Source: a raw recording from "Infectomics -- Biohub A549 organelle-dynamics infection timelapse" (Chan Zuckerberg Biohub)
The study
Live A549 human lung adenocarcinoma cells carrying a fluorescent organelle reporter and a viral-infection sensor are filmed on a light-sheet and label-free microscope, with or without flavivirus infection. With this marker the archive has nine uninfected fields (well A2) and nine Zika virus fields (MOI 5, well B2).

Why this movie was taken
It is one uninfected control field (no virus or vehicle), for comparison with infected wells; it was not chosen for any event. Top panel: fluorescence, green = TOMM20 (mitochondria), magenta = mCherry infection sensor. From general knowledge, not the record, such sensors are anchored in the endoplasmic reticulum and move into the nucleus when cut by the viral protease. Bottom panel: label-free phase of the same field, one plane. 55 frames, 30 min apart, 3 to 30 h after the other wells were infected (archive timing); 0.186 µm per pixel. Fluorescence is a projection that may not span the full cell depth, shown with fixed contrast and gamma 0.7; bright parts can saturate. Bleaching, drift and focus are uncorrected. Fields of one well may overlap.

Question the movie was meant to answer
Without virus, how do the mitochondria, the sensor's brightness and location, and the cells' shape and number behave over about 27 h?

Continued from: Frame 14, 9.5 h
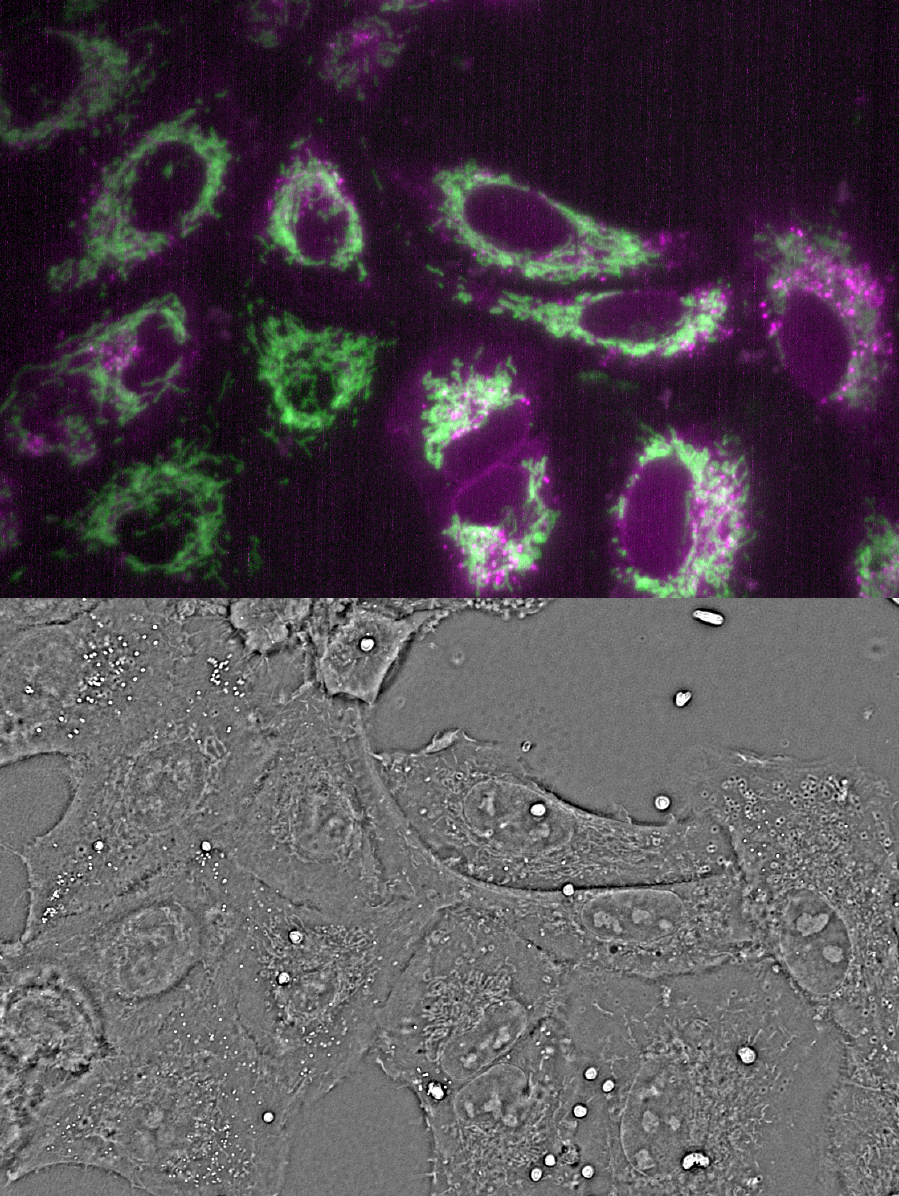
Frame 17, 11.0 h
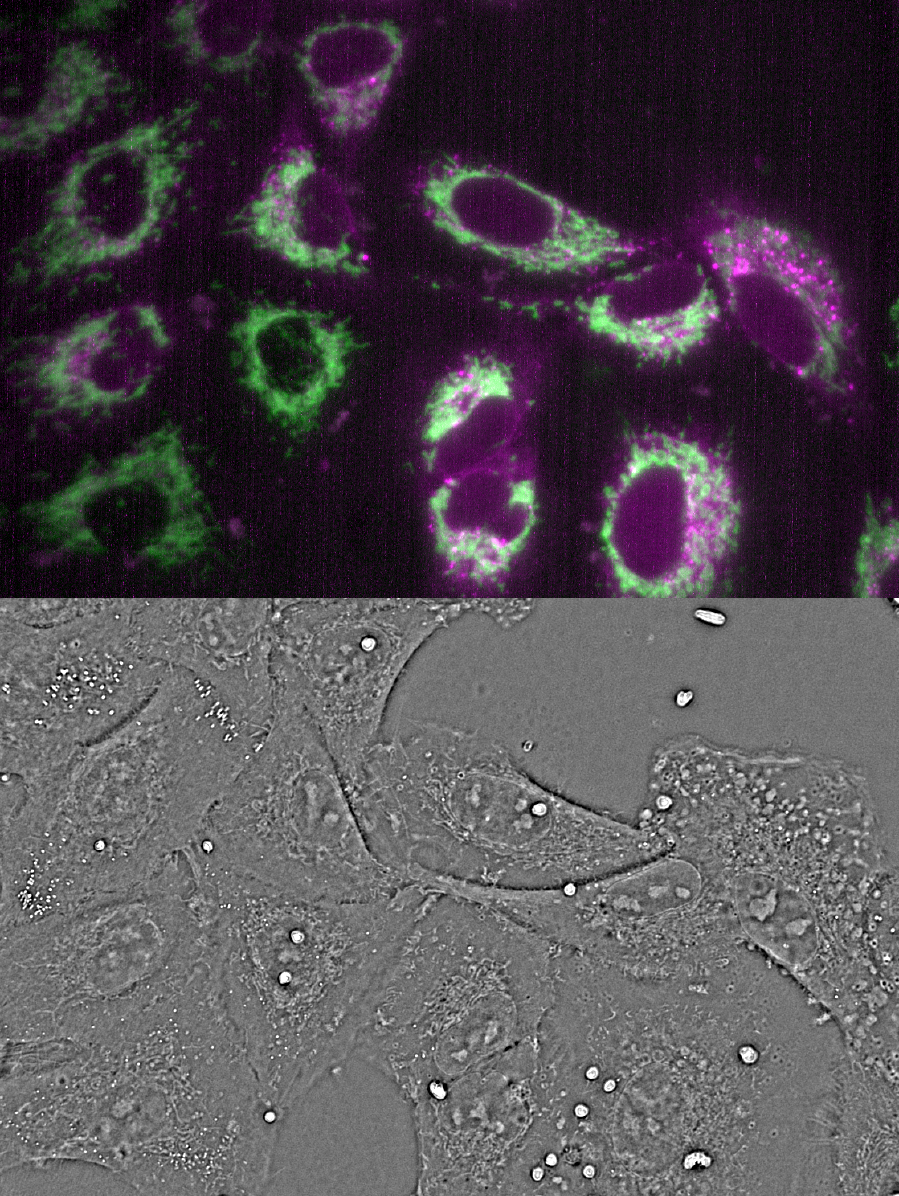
Mitochondria are redistributing as crowded cells change shape, and the changes reverse readily. The spindle-shaped cell advances its nucleus by about 5 µm into the space between its large neighbour and the granule-rich cell. Its mitochondria first shift beneath the nucleus and then, by 11.0 h, pack into a cap on the side away from the neighbour, leaving a beaded strand in the tail. This undoes most of the near-ring of 9.5 h and fits the idea that limited space excludes mitochondria. Behind the large cell, another cell makes the same switch from ring to crescent after 10.5 h, as its nucleus comes to lie against a steep, taut-looking margin.

The granule-rich cell pushes a lamella over open substrate, reaching the large cell's tip by 10.5 h, while its nucleus tilts and its sensor puncta stretch alongside.

The two upper-margin daughters flatten by 10.0–10.5 h. In the one fully in view, bright sensor clumps lie inside a mitochondrial ring at 10.0 h; by 11.0 h a smooth nucleus holds diffuse mCherry, and sensor and mitochondria have gathered at one pole, as expected when nuclei re-form and centrosome-based polarity returns. The rounded left-margin cell has flattened again by 10.0 h, with a tapered process, which fits leaving mitosis better than leaving the field. Elsewhere nuclear mCherry shows no clear rise, and the dark nucleus stays dark.

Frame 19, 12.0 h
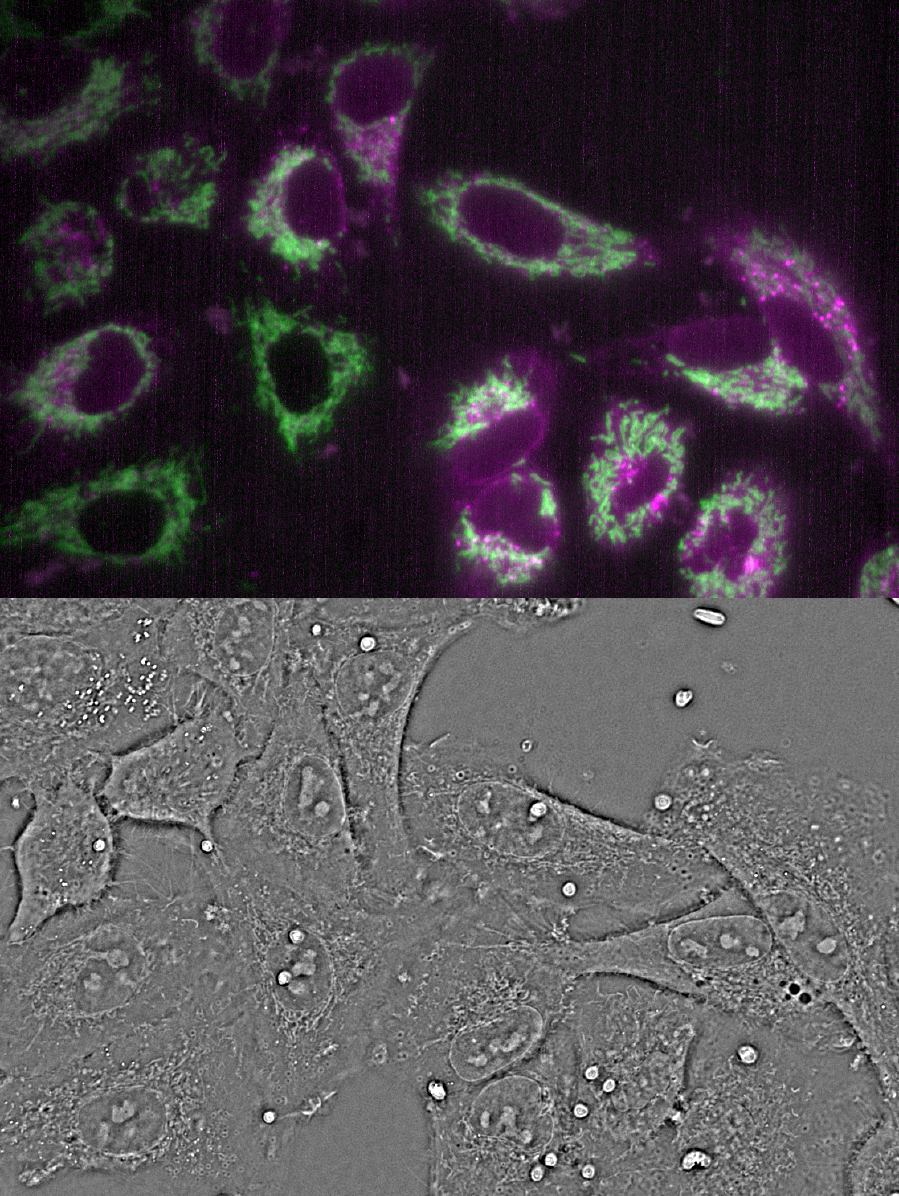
Two cells divide. The cell near the lower edge has lost its nuclear outline by 11.5 h. Its margin has pulled back, leaving radiating retraction fibres, and short, dispersed mitochondria surround a dark, elongated centre, probably the metaphase plate. By 12.0 h two daughters lie on either side of that axis, ringed by short, partly elongated mitochondria. In other cells, mitotic CDK1 drives such fission through Drp1, which helps share mitochondria between daughters [PMC7998912].

Its diffuse nuclear mCherry vanishes at 11.5 h and partly returns in both daughters, beside bright sensor clumps. This supports the 4.0 h idea that envelope breakdown mixes the pool and nuclear re-formation recaptures it, without virus.

At upper left, one cell has begun to pull in its margins by 11.5 h, with a coarse-textured centre that may be condensing chromatin but a still continuous mitochondrial network. By 12.0 h it is two angular, thick-edged daughters with shorter mitochondria, so fragmentation and most of its mitosis fell between frames.

The spindle-shaped cell presses its nucleus against the granule-rich cell's, which narrows into a crescent; its tail loses most of its mitochondria. The dark nucleus stays dark.

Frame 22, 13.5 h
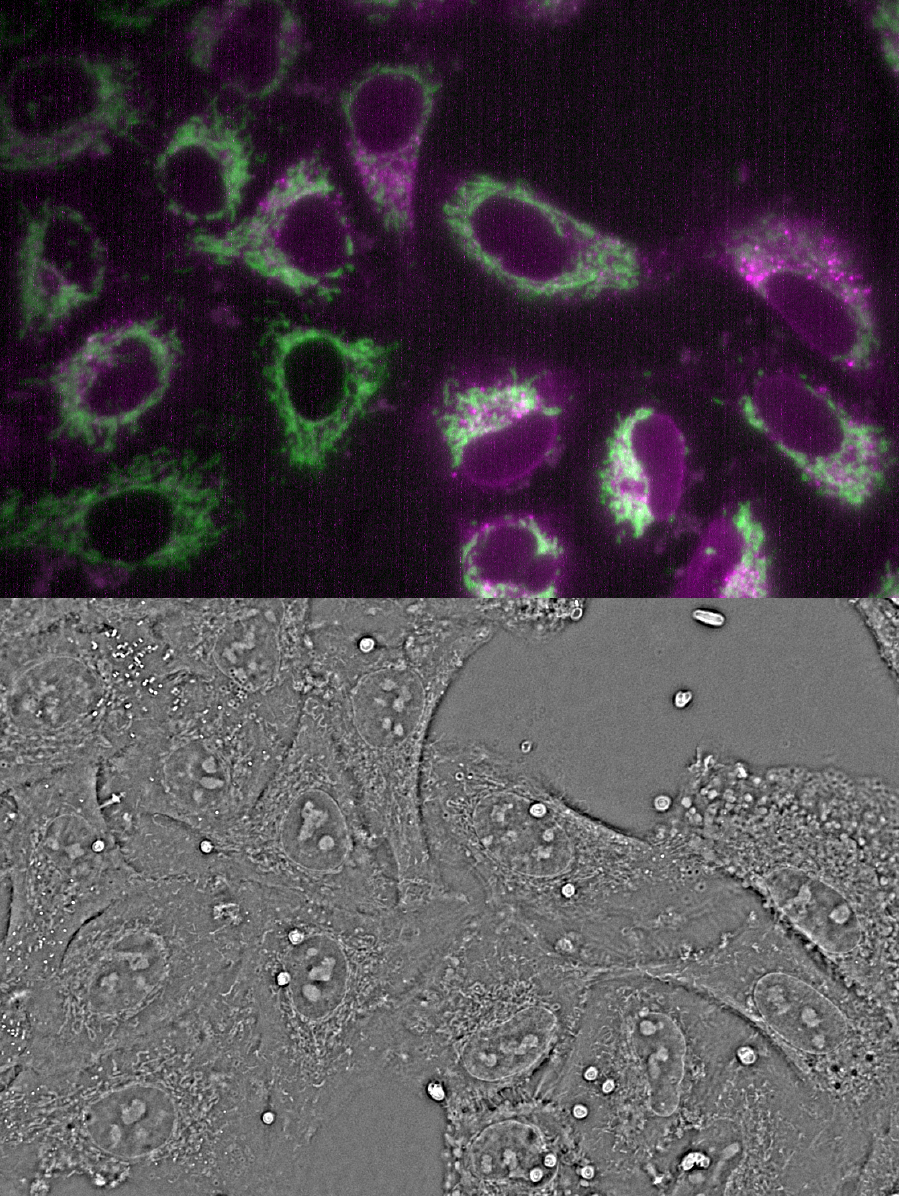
The four daughters born by 12.0 h are rebuilding interphase organisation, and the lower pair does so quickly. By 12.5 h its nuclei have enlarged and regained diffuse mCherry, while the clumps beside them disperse. In the one measurable throughout, nuclear mCherry at 12.5 h is about 30% above the parent's level before mitosis and falls to about 15% above by 13.5 h. This strengthens the idea of recapture by re-forming nuclei, and shows that mitosis alone can lift an uninfected nucleus above its own baseline, though only briefly. Their mitochondrial rings become dense caps facing away from the sister, probably gathered by microtubules around centrosomes inherited at opposite poles. The upper-left daughters flatten by 12.5 h, and their nucleoli become clear by 13.5 h.

The spindle-shaped cell's nucleus slides more than 10 µm past the granule-rich cell, with mitochondria now massed ahead and lining its sides. Freed from contact, the granule-rich cell's crescent nucleus becomes oval again, suggesting elastic recovery. Its outer margin then thickens and fills with vesicles, probably by retraction.

The paired nuclei move apart, with separate mitochondrial networks and a steep border between them by 13.0 h, so they belong to two touching cells. The dark nucleus stays dark.

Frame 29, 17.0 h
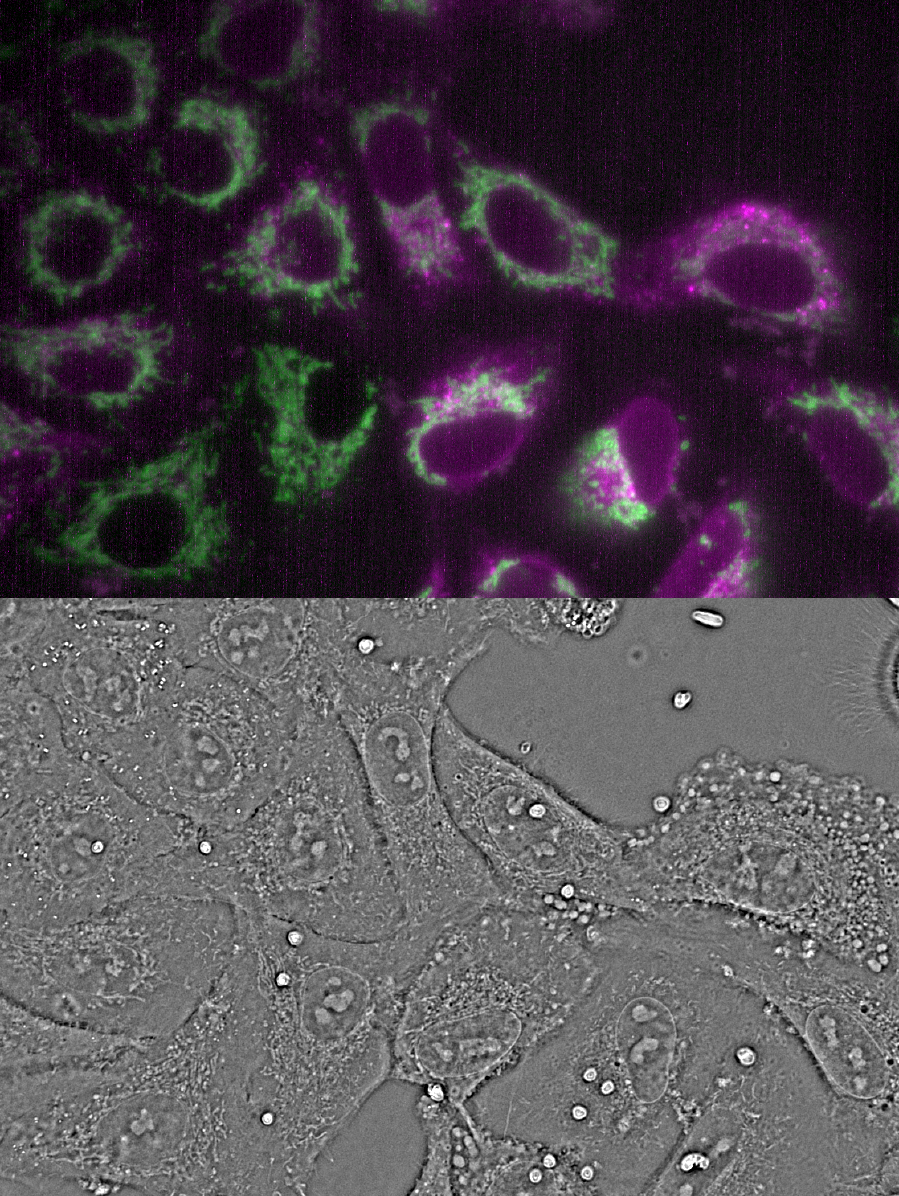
Mitosis continues in the control, while other cells rotate and re-polarise. An upper-left cell thickens and pulls in its margin by 14.5 h, with its mitochondria dispersed and its nuclear outline gone; two thick-edged cells lie there at 15.0 h, and by 16.0 h one is flat, with a nucleus capped by mitochondria. This is very probably another division, although the anaphase was not captured. At 17.0 h a cell at the right margin has rounded up with radiating retraction fibres, as in mitotic entry.

The granule-rich cell turns its nucleus from oblique to nearly horizontal, mostly by 16.0 h, as the spindle-shaped cell moves away toward the field edge. Its sensor-rich cytoplasm forms an arc over the nucleus, while vesicles line the free margin. Relief from the neighbour's push plus actomyosin tension could drive the rotation.

The dark nucleus becomes eccentric between 15.0 and 16.0 h, opening its mitochondrial ring into a crescent without evident fragmentation. It stays dark, and no other nucleus shows a clear sensor rise.

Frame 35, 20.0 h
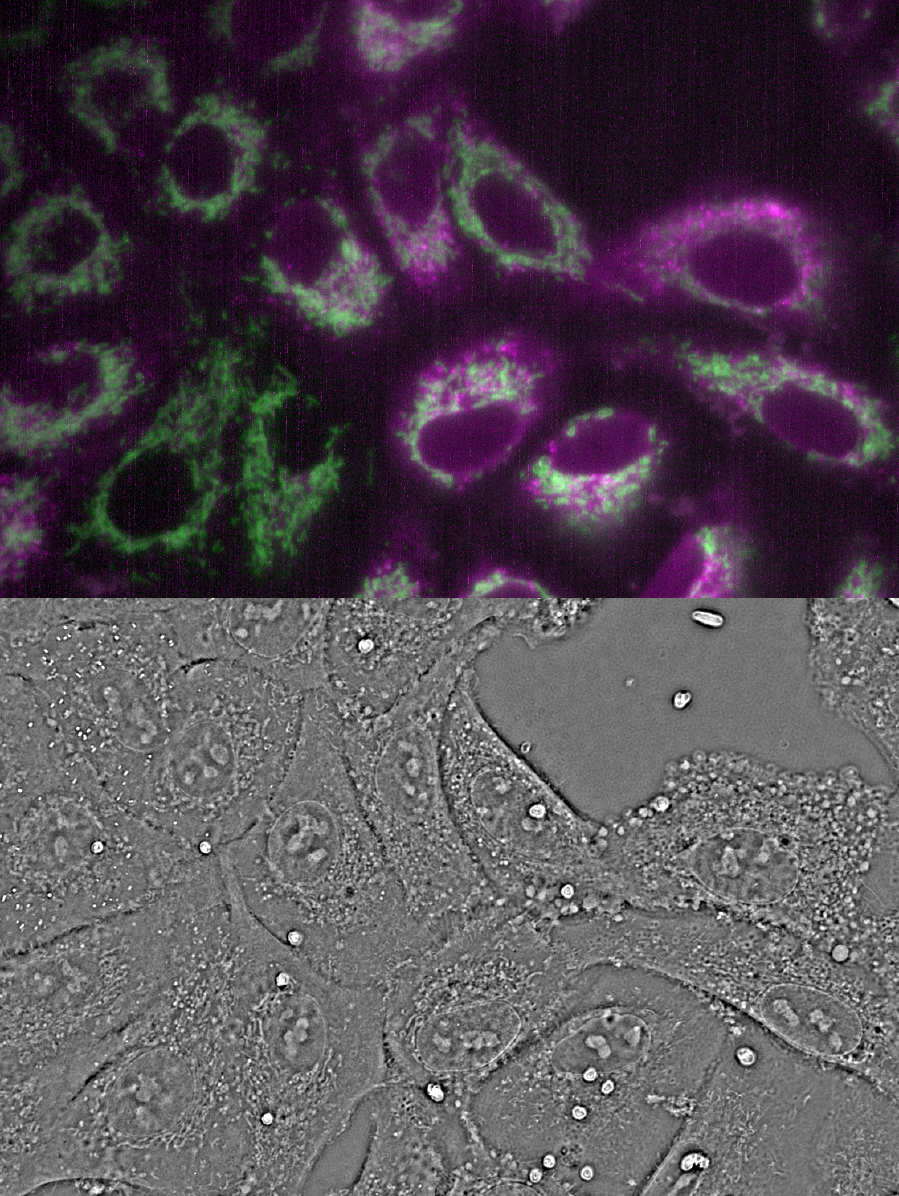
Cells at the lower right are re-polarising, and one moves its mitochondria around its nucleus. Its one-sided cap swings from beside the nucleus to below it, mostly from 18.0 to 19.5 h, while the nucleus's long axis turns the opposite way. Organelles therefore shift relative to each other rather than rotating as one body. Microtubule motors around a moving centrosome could explain this. Meanwhile the neighbour nearer the field edge extends over the top with mitochondria trailing toward its tip, and both nuclei end nearly parallel to their shared margin, suggesting mechanical alignment.

Rings and caps still interconvert: the left-centre cell gathers its ring into a cap after 18.5 h, and one above it closes a crescent into a ring.

The cell that rounded at the right margin at 17.0 h has probably divided by 17.5 h: a thick-edged cell with retraction fibres and a smaller blebbed body then lie at the field edge, and both spread by 18.5 h. No other division and no death is visible. The dark nucleus stays dark, and nuclear mCherry does not clearly rise elsewhere.

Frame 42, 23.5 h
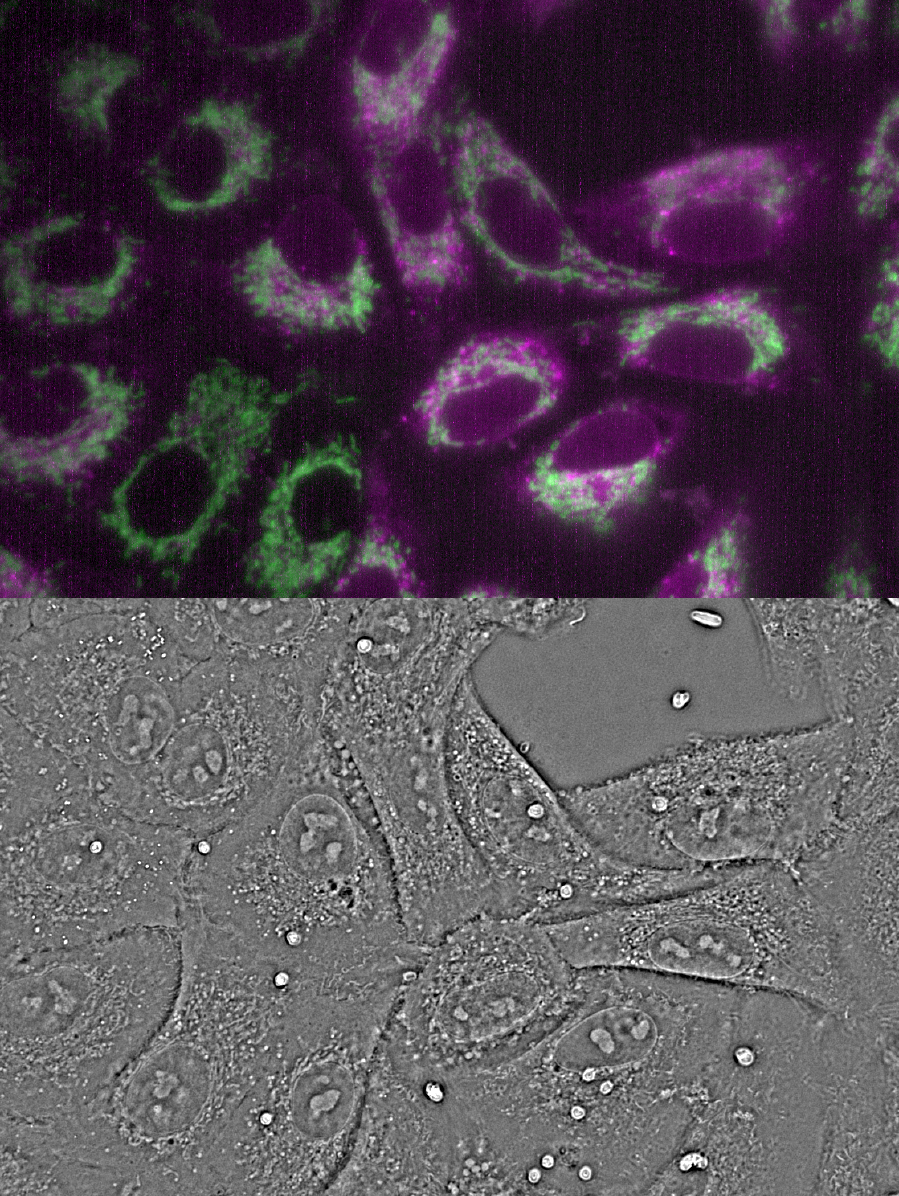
The granule-rich cell reorganises its free edge, replacing a knobbly, vesicle-filled border with a smooth, taut one by 22.0 h, so contractile actin has probably tightened there. One phase-dark vacuole lies beside its nucleus at 20.5–21.0 h, several are present at 22.0 h, and they are mostly gone by 23.0 h. Macropinosomes that split or shrink are a likely explanation, and similar dark vesicles appear in a cell near the centre; vacuoles alone therefore do not indicate infection. Its nucleus ends at the margin away from the open substrate, with sensor and mitochondria massed on the free side. The sensor arc dims and blurs, perhaps partly through focus.

Below it, the elongated cell moves its nucleus back by more than a nuclear length, mostly after 21.0 h, and gathers its trailing mitochondria into a cap. The large central cell instead sends parallel mitochondrial filaments into a lengthening process, probably along microtubules.

One dark-nucleus cell nearly closes its mitochondrial ring; both dark nuclei stay dark. No division, death or clear nuclear sensor rise occurs.

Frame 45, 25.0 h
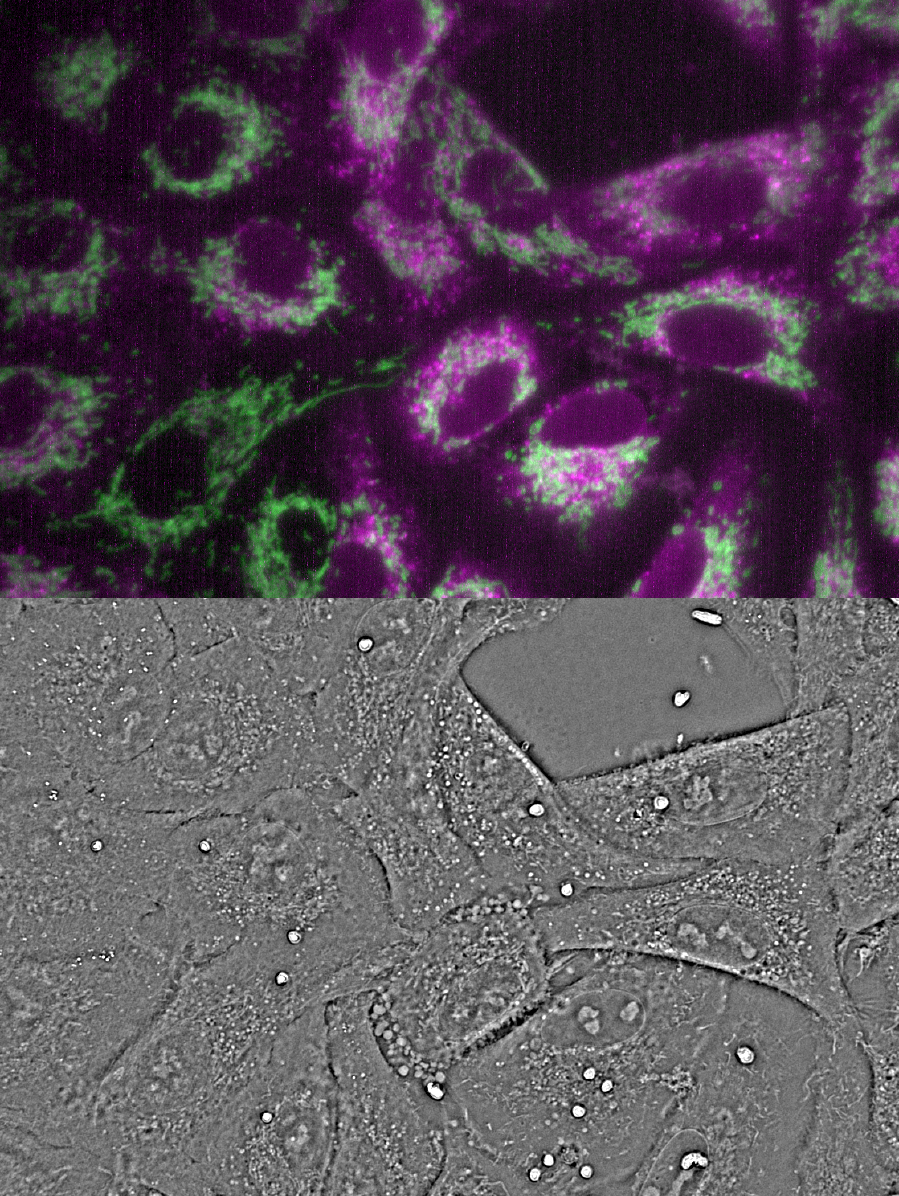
Cells re-polarise at different places in the sheet, and their mitochondria track the new shapes. The larger dark-nucleus cell turns from ring-bearing to spindle-like: a few filaments lead out by 24.0 h, and by 25.0 h a long, thin mitochondrial strand reaches toward the cell cluster at the centre. This looks like transport along microtubules aligned in a new process. Its smaller dark-nucleus neighbour instead closes its ring. Both nuclei stay dark.

In the granule-rich cell, the nucleus moves about 5 µm from the inner margin toward the cell centre, and by 24.5 h mitochondria and sensor puncta flank it and puncta line its inner side. Its free edge stays taut, so that tension alone does not hold the nucleus off-centre. The large central cell's parallel filaments bunch into a broader, shorter cluster, partly undoing its extension.

Below them, a former paired-nucleus cell gains a steep margin by 24.0 h and a row of large vesicles or blebs at its lower edge by 25.0 h, probably by retraction; its nucleus still holds mCherry, arguing against mitosis. No division, death or clear nuclear sensor rise occurs.

